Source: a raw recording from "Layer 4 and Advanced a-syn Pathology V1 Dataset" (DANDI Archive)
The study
Alpha-synuclein preformed fibrils, which seed Lewy-like aggregates, were injected into mouse primary visual cortex (V1). Neuronal calcium was then imaged in vivo, in layer 4 at 3-6 months and in other mice at an advanced stage of pathology (11-13 months).

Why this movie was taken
It is one of many recordings collected to follow V1 activity after injection, and was not chosen for what it shows. Live Scnn1a-Cre:GCaMP8s mouse 1844, 3 months after injection; the file does not say whether it got fibrils or was a control. The run is labelled DG, read as drifting gratings; stimulus times are not stored. Two-photon imaging of GCaMP8s, mainly in layer 4 excitatory neurons: it brightens when they fire and does not label aggregates. Left: fluorescence, fixed contrast. Right: same field, dF/F above each pixel's 30th percentile in this clip, black 0% to white +76%; falls below baseline are not shown, fine speckle is noise and embossed edges are tissue motion. Raw rate 10 Hz, 4 frames averaged (0.4 s per movie frame), so fast events are blurred. The clip is a 59.6 s excerpt (raw frames 765-1364 of 1500), rigidly aligned and smoothed. Depth and scale not recorded; the view may be rotated or mirrored.

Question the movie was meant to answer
Which cells in this field change in calcium signal during the visual stimulation run, when, and is any activity shared between cells?

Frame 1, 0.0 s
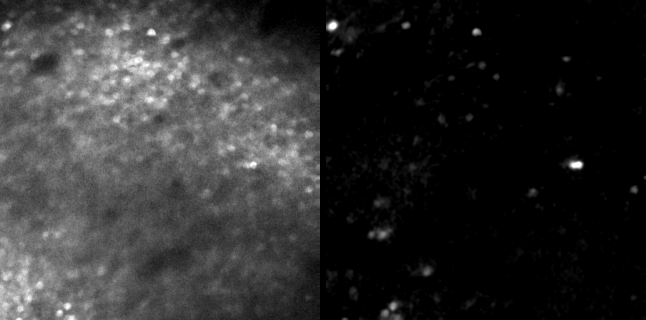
The system is a patch of mouse primary visual cortex where mainly layer 4 excitatory neurons carry GCaMP8s. In normal V1 these cells receive visual drive from the thalamus and excite one another locally, while inhibitory neurons limit their firing. Spikes open voltage-gated calcium channels, and the calcium that enters brightens the sensor. Many V1 neurons prefer particular grating orientations, with differently tuned cells intermixed, so successive gratings should recruit different scattered subsets. The recording asks which cells respond and which fire together, part of a study of whether seeded alpha-synuclein disturbs this; whether this mouse received fibrils is unknown.

Labelled somata crowd into a broad band and a smaller group, separated by a zone with few distinct cell bodies but diffuse fluorescence, presumably neuropil and out-of-focus cells. The plane may cross tissue depth obliquely, or expression may be patchy. Dark voids are probably blood vessels.

Activity is sparse now. One compact source at the band's edge, perhaps two touching cells, is far above baseline, as are a few isolated somata; a small cluster near the second group is moderately raised. Most labelled cells stay near baseline. Faint, grainy elevation in the soma-poor zone could be weak neuropil activity or noise. One frame cannot show whether any of this is stimulus-driven.

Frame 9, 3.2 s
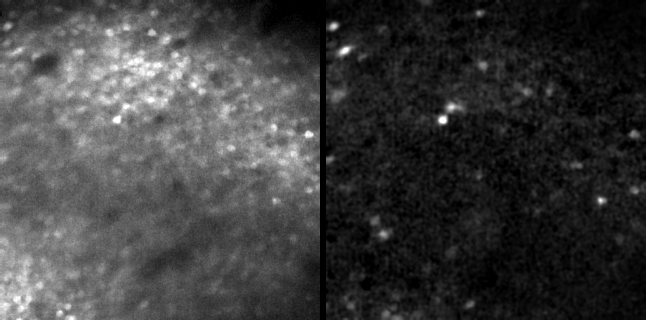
A different handful of neurons is now active, so firing has passed between sparse subsets while most labelled cells stay near baseline. The paired source at the band's edge was strongest at the start and had faded considerably by 1.2 s, as expected when its firing slows and calcium is cleared. A neuron on the soma-poor side of the main band then rose from barely detectable at 1.6 s to strong by 2.0 s. It stays high through 3.2 s, longer than GCaMP8s typically takes to decay after a single spike, so it probably kept firing.

An irregular patch beside it rose with it. This could be a co-active neighbour sharing input, or the same cell's dendrite or out-of-focus signal. By 2.8 s, two distant sources had joined: an elongated one near the presumed vessel and a soma on the soma-poor side toward the band's other end. A grating change could cause such staggered recruitment, but so could spontaneous activity. The field-wide haze rises about 5% between 2.8 and 3.2 s; this is probably neuropil activity, but alone it does not show that the cells fire in synchrony.

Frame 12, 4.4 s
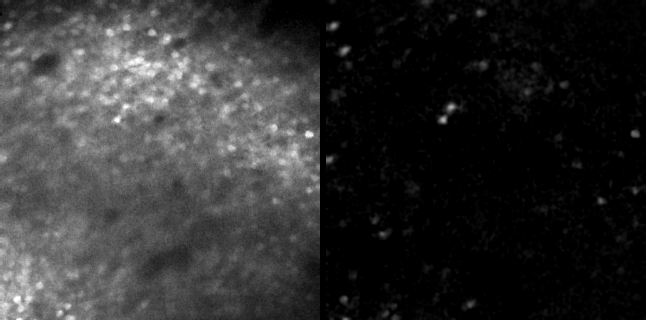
Most of the active neurons are now quieting, each at its own rate, so their firing is probably slowing while calcium is pumped out and buffered. The soma on the soma-poor side toward the band's other end drops sharply by 3.6 s, suggesting a brief burst. The strong neuron on the soma-poor side declines over the full 1.2 s, slow enough that some spiking probably continued.

Its partner stays strong through 4.0 s while that neuron fades, and it narrows to a compact, soma-sized spot. This favours a separate neighbouring cell over a dendrite of the same neuron. The two overlap in activity, perhaps through shared input, but are not locked together.

Two other cells, at opposite margins of the field, brighten by 3.6 s; one remains raised at 4.4 s while the other has weakened. The diffuse haze also falls by roughly a tenth between 3.6 and 4.4 s. A decline in neuropil activity probably accounts for most of this. It adds to the cells' apparent decline, but the strong neuron falls by far more than its surroundings.

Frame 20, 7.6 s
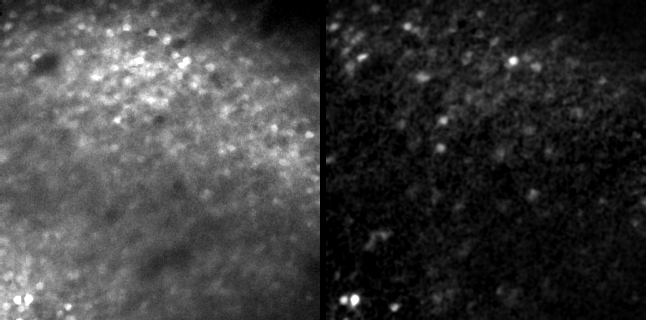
Activity passes to new neurons, and by 7.2 s more cells are raised together than at 4.4 s, still a small minority. In the smaller soma group one neuron switches on by 4.8 s and stays high, suggesting sustained firing. Its immediate neighbour rises only between 6.4 and 7.2 s, then outshines it. Their overlapping but offset activity fits partly shared drive with different tuning or thresholds, rather than one common burst.

The strong neuron on the soma-poor side and its partner also uncouple. Both fade by 6.0 s, then the strong neuron recovers while the partner stays quiet, strengthening the case for two separate cells. Within the band, a cell weakly raised at 4.8–5.6 s subsides, then jumps by 7.2 s, so it was probably recruited again. A soma on the soma-poor side rises over the same interval.

This scattered co-activation could follow a new grating or a spontaneous network event. Haze rises modestly with it, as expected if local neuropil is active too, but the haze alone cannot identify the cause.

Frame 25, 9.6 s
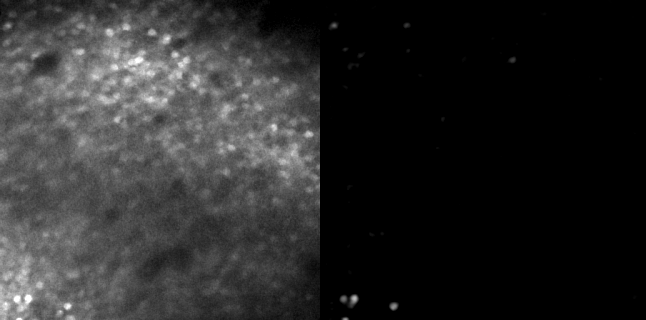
The scattered co-activation in the main band winds down while a local cluster in the smaller group keeps going, so the two populations are not simply following one shared burst. The re-recruited band neuron falls steeply by 8.4 s, then lingers at a low level. The two cells on the soma-poor side also fade, probably as firing slows and calcium is cleared. A patch within the band and a soma farther along it rise briefly at 8.0 s, then weaken, suggesting short, separate recruitment.

In the smaller group, the two neighbours stay high through 9.2 s, and a third cell nearby remains strong to 9.6 s. Persistence this long implies continued spiking, perhaps from a shared preferred stimulus or local excitation.

Between 9.2 and 9.6 s the haze drops by about 12% everywhere at once and the remaining active cells fall with it. The loss scales with local brightness and the soma pattern stays in register, which argues against stray light or a focus shift. A synchronous fall in neuropil and somatic firing is the likeliest reading, although a brightness change could contribute to the sudden step.

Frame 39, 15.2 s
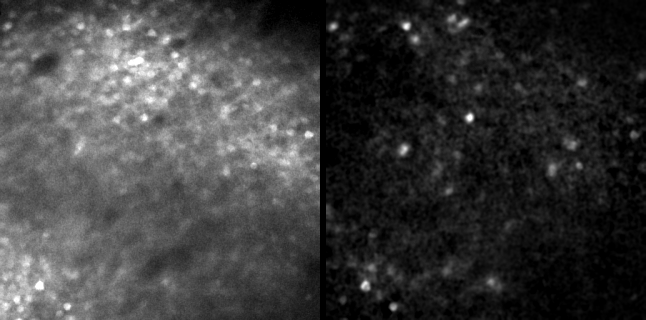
After a field-wide pause, activity restarts in the smaller soma group and then moves to a new, scattered set of neurons in and beside the main band. From 9.6 to 10.4 s the haze stays low while the smaller group's bright cells keep fading, as expected if they have largely stopped firing and calcium is being cleared. By 11.2 s the third cell and one of the two neighbours jump back to high signal as the haze recovers, so both were probably recruited again. The other neighbour keeps fading. One of the re-fired cells declines steadily; the other weakens by 13.6 s, then partly recovers.

Brief recruitment follows: cells near the presumed vessel peak around 12.0–12.4 s and are largely down by 14.0 s, while another in the smaller group peaks around 13.2 s.

Between 13.2 and 14.4 s, a soma at the band's soma-poor edge and a separate elongated source switch on, and both strengthen by 15.2 s. Cells farther along the band rise with them, and others at its far margin join by 15.2 s. Such distributed, near-simultaneous onset suggests shared drive, perhaps a new grating, but spontaneous activity remains possible. Most labelled cells do not join.

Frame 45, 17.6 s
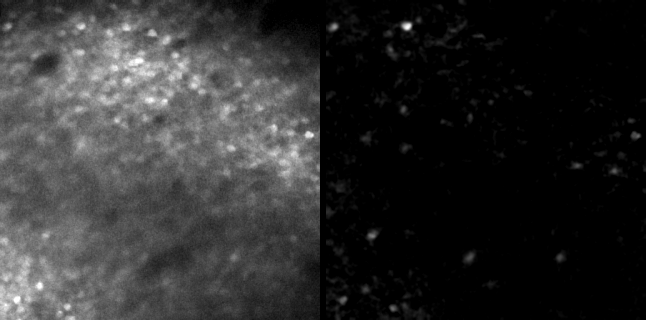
The co-active set from 15.2 s disperses as its neurons quiet at different rates, so any shared drive was brief and did not lock the cells together. The soma at the band's soma-poor edge declines steadily to a faint remnant by 17.2 s, consistent with firing slowing and calcium being cleared. The elongated source dims by 16.4 s but partly recovers at 16.8 s, perhaps from renewed spiking. In the smaller group, one bright cell fades before its neighbour.

Replacements join one by one. A neuron near the elongated source switches on between 15.6 and 16.0 s, then decays over about a second. Another, bordering the smaller group, rises by 16.8 s as cells at the band's far end also brighten.

At 17.6 s the haze falls by about 11% across the field and most cells dim with it, another probable pause in population firing. Slight tissue displacement accompanies it and makes weak changes unreliable. Some neurons escape the pause: a far-margin soma that had faded rises sharply, and two sources in the soma-poor zone stand out, so these are probably firing.

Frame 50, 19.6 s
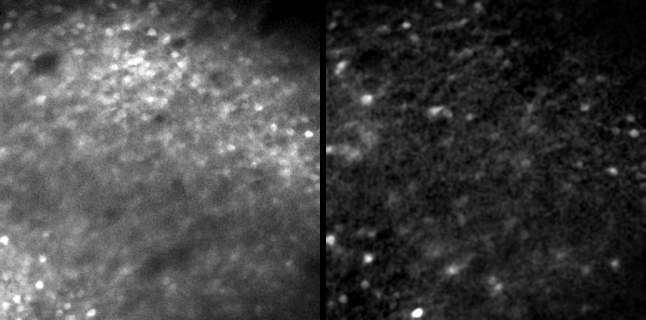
Neurons in the smaller soma group fire first, and cells beside the main band follow about a second later, so recruitment here is staggered rather than one common burst. Two smaller-group neurons rise at 18.0 s, and one of them strengthens further by 18.4 s. Both stay high to 19.6 s, implying continued spiking. A third joins by 18.8 s and soon becomes the strongest source. The first two switch on while the rest of the field is still at its low point, and the haze around them rises as it falls elsewhere, so the pause spares this local population.

The far-margin soma peaks around 18.0–18.4 s, then fades as its firing probably slows. The two sources in the soma-poor zone decay by 18.4 s.

By 19.2 s, several sources along the band's soma-poor side brighten, with a diffuse patch nearby that probably reflects local neuropil or out-of-focus cells. This near-simultaneous onset suggests shared input, perhaps from a new grating. Haze recovers with them, probably including neuropil activity, but these sources stand well above it.

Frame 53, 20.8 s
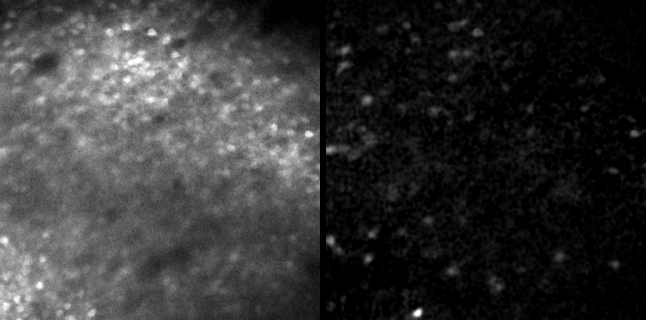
The neurons recruited along the band's soma-poor side now quiet, while the third smaller-group cell, the strongest source since about 18.8 s, stays bright. Because it holds up as the field dims, it has probably kept spiking for about two seconds. An earlier-firing cell in its group declines steadily, so their shared activity again ends cell by cell.

Before the decline, a few more cells join. Two adjacent sources inside the band switch on by 20.0 s, then fade together by 20.8 s. This fits a brief burst from common input or mutual excitation, though spillover between neighbours is possible. Beside the presumed vessel, a source that was strong by 19.6–20.0 s fades as its neighbour, already active near 3 and 12 s, peaks at 20.4 s, a handover suggesting separate cells.

On the soma-poor side, two touching sources stay strong to 20.0 s, then drop sharply. Haze falls over the same interval but by much less than these sources, so slowing firing and calcium clearance probably explain most of the loss.

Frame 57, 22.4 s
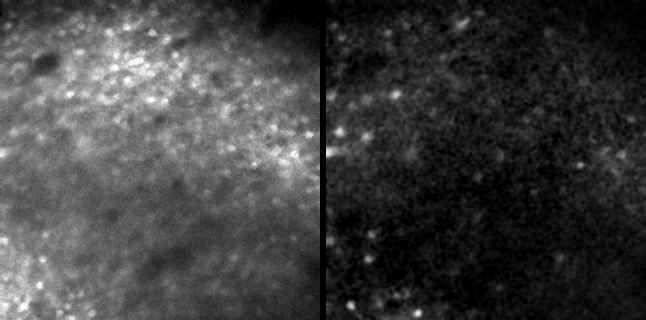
A new local group of neurons is being recruited on the main band's soma-poor side, while most of the smaller group's earlier activity winds down. Between 21.2 and 21.6 s, two cells along that side brighten clearly and another starts to rise; one keeps strengthening to 22.4 s. They stay raised at 22.0 s, when the haze falls, so renewed firing explains them better than the haze does. A neighbour joins only by 22.4 s, as a source at the field's margin recovers. Shared drive reaching cells with different tuning or thresholds could produce this stagger. The paired source that opened the clip, toward the band's far end, also switches on again by 21.6 s and weakens after 22.0 s.

In the smaller group, the long-active strongest cell finally dims at 22.4 s. Another peaks around 21.6 s, an earlier-firing cell recovers by 22.0 s and a fresh one switches on. Near the presumed vessel, both members of the recent handover fade toward baseline, consistent with brief bouts of firing followed by calcium clearance.

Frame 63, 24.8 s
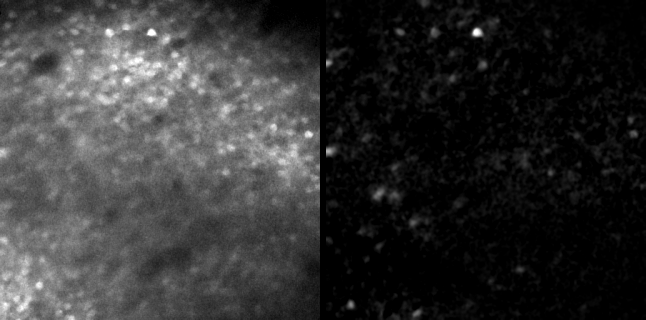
Firing hands over from the cells recruited along the band's soma-poor side to one very strong neuron at the band's far edge and a loose group in the soma-poor zone. The earlier recruits again stop separately: one falls within about 0.4 s, two fade over roughly 1.5 s, and the source at the field's margin holds until 24.4 s. In the smaller group, one cell persists while most others subside.

The far-edge neuron goes from faint at 22.8 s to near the display ceiling by 23.2 s, probably as a burst floods it with calcium. Its persistence to 24.8 s implies continued spiking, though clipping may hide fluctuations. Two somata along the same edge join by 24.0 s, with others deeper in the band.

In the soma-poor zone, one source rises from 22.8 s, with neighbours following by 24.0 s. Their overlap suggests partly shared drive, but their blurred outlines could include out-of-focus cells or neuropil. The field-wide dimming at 24.8 s probably exaggerates the final declines.

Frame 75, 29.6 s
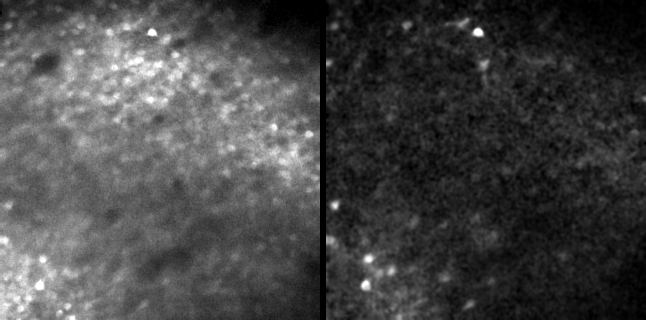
Firing pauses across the field, then restarts in a scattered set of neurons, and a local smaller-group set is recruited late. From 25.2 to 26.0 s the haze falls by about a tenth and the far-edge neuron decays to roughly a quarter of its earlier signal, so it probably stops firing and clears calcium. It rises sharply again by 26.4 s, reaches the display ceiling by 26.8 s and stays high to 29.6 s, a second bout of spiking. It does not restart alone: a soma beside it along the same edge, another at the field's margin and several in and beside the smaller group also rise from near baseline at 26.4–26.8 s, then decline at different rates. The soma-poor sources instead fade gradually, barely visible by 28.0 s.

In and beside the smaller group, recruitment is stepwise: a margin cell is on by 26.4 s and persists, another is strong by 28.4 s, and two more jump between 28.8 and 29.6 s with weaker neighbours. They rise well above the field-wide haze, which also climbs at 29.6 s. The final clustered onset suggests shared input or local excitation, perhaps from a new grating, but spontaneous activity remains possible. Most of the main band does not join.

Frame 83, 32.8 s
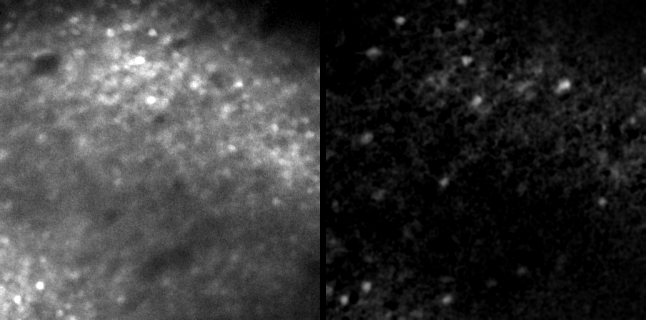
Activity moves from the smaller group and the far-edge neuron into scattered cells of the main band and its soma-poor side. The far-edge neuron falls in steps from 29.6 s, to about 40% of its signal by 31.6 s and near baseline by 32.8 s, as expected when its long bout of spiking ends and calcium is cleared. The smaller-group cells peak near 30.0 s but stop separately: one is falling by 30.8 s, while the strongest stays high to 31.2 s, then declines. As they quiet, one cell beside the group peaks around 31.2–31.6 s and another switches on by 31.6 s, so local recruitment continues.

On the soma-poor side, one cell peaks at 31.2–31.6 s and others follow by 32.4 s, with several band somata. This staggered spread fits shared drive, perhaps a new grating, reaching differently tuned cells, though spontaneous activity could do the same. The band's diffuse rise at 31.2–31.6 s may be partly motion, given its embossed texture. At 32.8 s the field dims, yet one band source strengthens, so it is probably still firing.

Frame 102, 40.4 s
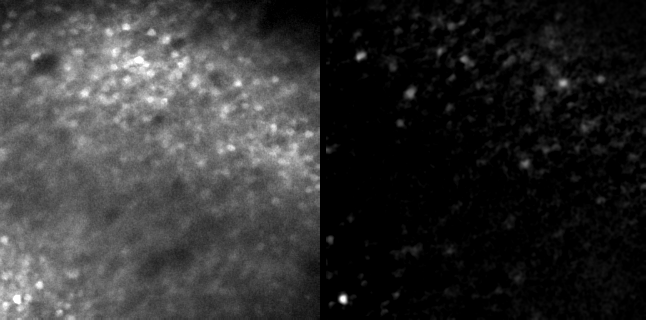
A field-wide pause is broken first by the smaller soma group, and scattered main-band neurons follow. From 33.6 to 34.4 s the haze sits at its lowest and cells active before it decay, so most firing has probably stopped. Two smaller-group neurons instead rise at 34.4 s, while the rest of the field is still low, and are very bright by 34.8–35.2 s with others raised. Haze recovers first around them, fitting shared local input and neuropil activity. A few band cells fire by 36.0 s; the two smaller-group cells weaken by 36.8 s.

At 38.0 s a different smaller-group cell jumps on, together with a soma-poor-side neuron and the source beside the presumed vessel, so here the two populations start together. The smaller-group cell stays bright to 40.4 s, implying sustained spiking, and the vessel-side source climbs to a peak at 39.2 s. The band neuron that was strengthening at 32.8 s, faint by 34.0 s, fires again at 39.2 s with a neighbour. This overlap could reflect a new grating or spontaneous drive. These decline by 40.4 s as another soma-poor-side cell brightens. Embossing makes the band's weaker changes unreliable.

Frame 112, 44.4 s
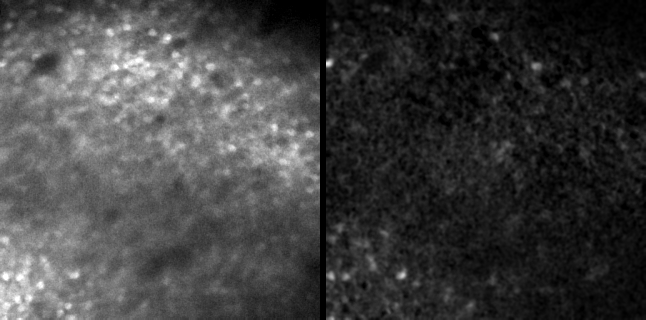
Firing in the main band winds down while the smaller soma group sustains activity and recruits new members, after which two widely separated neurons join. The band and soma-poor-side cells raised at 40.4 s are mostly faint by 41.2–41.6 s. The smaller-group neuron active since 38.0 s stays strong to 41.6 s, then weakens, and a neighbour jumps on by 41.6 s, so their firing overlaps but is offset. At 42.0–42.4 s the haze falls again across the field; both cells remain visible but lose about half their signal by 42.4 s, as expected from calcium being cleared during another pause.

By 43.2 s, a band neuron beside a dark void and a soma at the field's margin are strongly active, along with several weaker smaller-group cells. Near-simultaneous recruitment over such distances as the pause ends fits shared drive, perhaps a new grating, though spontaneous activity remains possible. The band neuron has weakened by 44.4 s, while the smaller-group neighbour persists and another cell there strengthens from 43.2 s onward. The rising field-wide haze at 44.4 s is probably neuropil activity.

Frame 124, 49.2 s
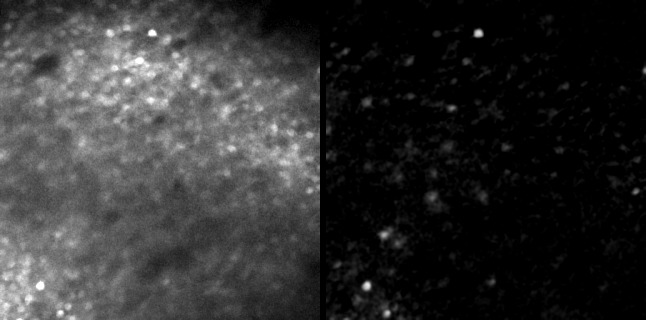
After a brief lull, neurons in both populations fire within about a second of one another. The margin soma, the band neuron beside the void and the strengthening smaller-group cell all weaken by 45.2 s. The far-edge neuron, only hinted at by 46.0 s, is at the display ceiling by 46.4 s, and a band cell near it switches on at the same time. More band cells join by 47.6 s. In the smaller group one neuron sharpens at 47.2 s and its neighbour jumps to the display ceiling by 47.6 s.

This staggered, widespread onset fits shared drive, perhaps a new grating, though embossing from tissue displacement, strongest at 46.8 s, makes weak changes unreliable. Haze rises locally around the far-edge neuron, probably active neuropil with some contribution from that motion.

The far-edge neuron and both smaller-group cells remain raised at 49.2 s, implying continued spiking, while most band cells fade sooner. A source bordering the smaller group switches on abruptly at 48.8 s and persists as the field dims at 49.2 s, so it is newly active.

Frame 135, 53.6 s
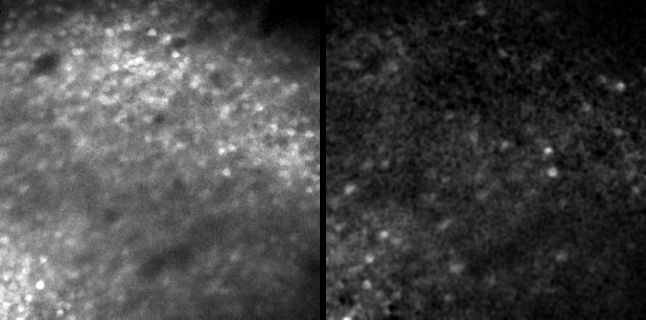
The group firing seen at 49.2 s breaks up in another field-wide pause, and activity returns to small, changing subsets of neurons. Between 49.2 and 50.4 s the haze drops and the far-edge neuron decays to about a fifth of its signal, staying weak at 50.8 s as other signal recovers, so its bout of spiking has ended and its calcium is being cleared. A cell at the field's margin beside the smaller group instead jumps at 49.6 s, so the pause is not complete. The strong smaller-group neuron also fades through the pause but partly recovers at 50.8 s, when several neighbours join. They decline together by 52.8 s, which fits shared local input.

Firing then passes along the main band's soma-poor side. One cell rises by 52.0 s, holds at 52.8 s and fades by 53.6 s, when two close neighbours switch on together with a soma farther along the band. This near-simultaneous onset suggests common drive, perhaps a new grating, though spontaneous activity remains possible. The source bordering the smaller group weakens but persists, then strengthens again by 53.6 s, as other cells there brighten. Haze climbs about 12% field-wide at that moment, probably partly neuropil, and inflates the weaker rises.

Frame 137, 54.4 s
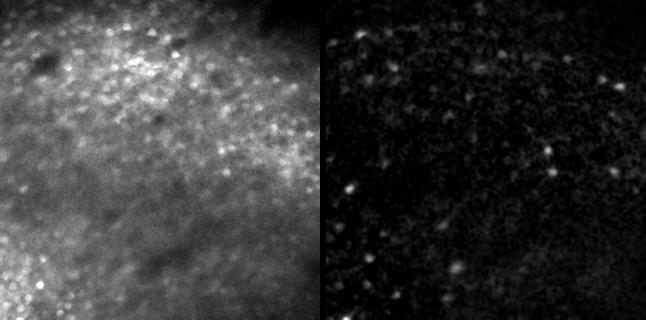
The coordinated firing that began at 53.6 s spreads to more scattered neurons, strengthening the case for a shared drive that crosses both soma-dense areas and the zone between them. By 54.0 s, the two close neighbours on the band's soma-poor side brighten further, the soma farther along the band is joined by one beside it, and two sources in the soma-poor zone rise clearly. They do so while the haze slips slightly, so spiking explains their rise better than the field-wide increase that could have inflated weak signals at 53.6 s. Timing fits a new grating, but spontaneous network activity could look the same.

Not every cell follows: one smaller-group neuron is already fading at 54.0 s, while another stays raised. At 54.4 s the field dims by about 6%, yet a soma at the band's far edge and another near its soma-poor margin strengthen, so recruitment probably continues. The two close neighbours lose about a third of their signal, several times more than the haze change, so their firing probably slows and calcium starts to clear; a soma-poor-zone source barely falls.

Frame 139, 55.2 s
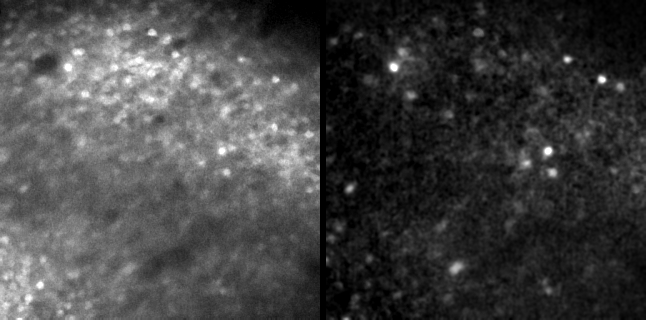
The coordinated firing now concentrates in the main band as the smaller soma group drops out, so any shared drive reaches the two populations unequally or for different durations. A neuron beside the presumed vessel goes from weak at 54.4 s to strong by 54.8 s, then nears the display ceiling. At the band's far edge, one soma rises over both steps, while another, briefly active at 54.0 s, jumps by 55.2 s as its neighbour stays nearly level. Their different time courses favour separate cells with different tuning or adaptation. A faint thread leading from the late riser may be its calcium-filled dendrite.

Of the two close neighbours on the soma-poor side, one surges and the other recovers, with a third cell strengthening alongside. Since all three had fallen at 54.4–54.8 s by much more than the haze, this is probably a second burst of spiking rather than one continuous bout. Haze rises across the band by 55.2 s, but the compact somata far exceed it. The smaller-group cells already weaken by 54.8 s and do not recover as the haze returns, consistent with spiking slowing.

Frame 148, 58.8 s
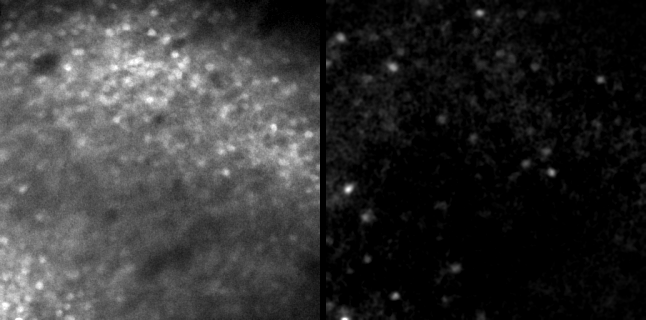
The coordinated firing reaches one more set of main-band neurons, then breaks up as activity shifts toward the smaller soma group and the field's margin. By 56.0 s, at least three band sources switch on together, one of them two-lobed and probably two touching cells, while the far-edge somata are already falling. The recruits decline over the next 1–2 s, consistent with a brief burst followed by calcium clearance. The neuron beside the presumed vessel fades more gradually.

In the soma-poor-side trio, one cell weakens steadily while another dips at 56.0 s, then climbs to become the strongest by 57.6 s, so neighbours share an active period without sharing a time course. One smaller-group cell is on by 56.4 s and fades as another appears by 57.6 s; a margin soma switches on by 58.0 s. Embossing makes weaker late changes unreliable. Haze dips at 58.8 s by about 7%, less than in the earlier pauses, while several soma-poor-zone and smaller-group cells remain bright, so any lull in firing is partial. Whether gratings drive these shifting, partly shared subsets remains untested without stimulus times.

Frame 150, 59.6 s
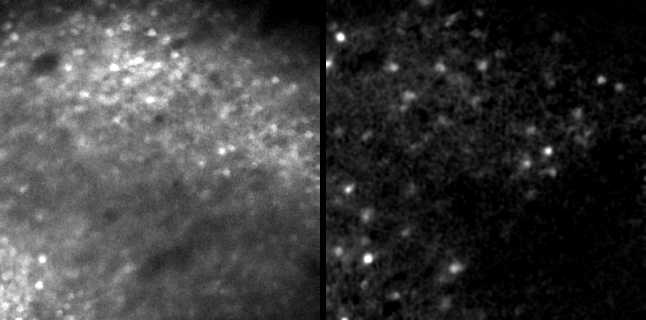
Neurons in the smaller soma group, the main band and the soma-poor-side trio become active together, so the clip ends during another widespread but selective recruitment. One smaller-group neuron climbs from faint to the display ceiling by 59.6 s, and a soma at the field's margin near a dark void rises alongside it. Both far exceed the returning haze, so spiking explains them better than recovery from the dip. One nearby source looks ring-shaped, as expected if the sensor is excluded from the nucleus.

In the trio, the recently strongest cell fades as another takes over and the third rises modestly, again showing overlapping but separate firing. One band neuron is on by 59.2 s and others join by 59.6 s, while a far-edge soma drops out.

Across the clip, most labelled cells stay near baseline while small subsets change. Their partly shared timing suggests common drive, but without stimulus times neither grating responses nor any effect of alpha-synuclein can be established.

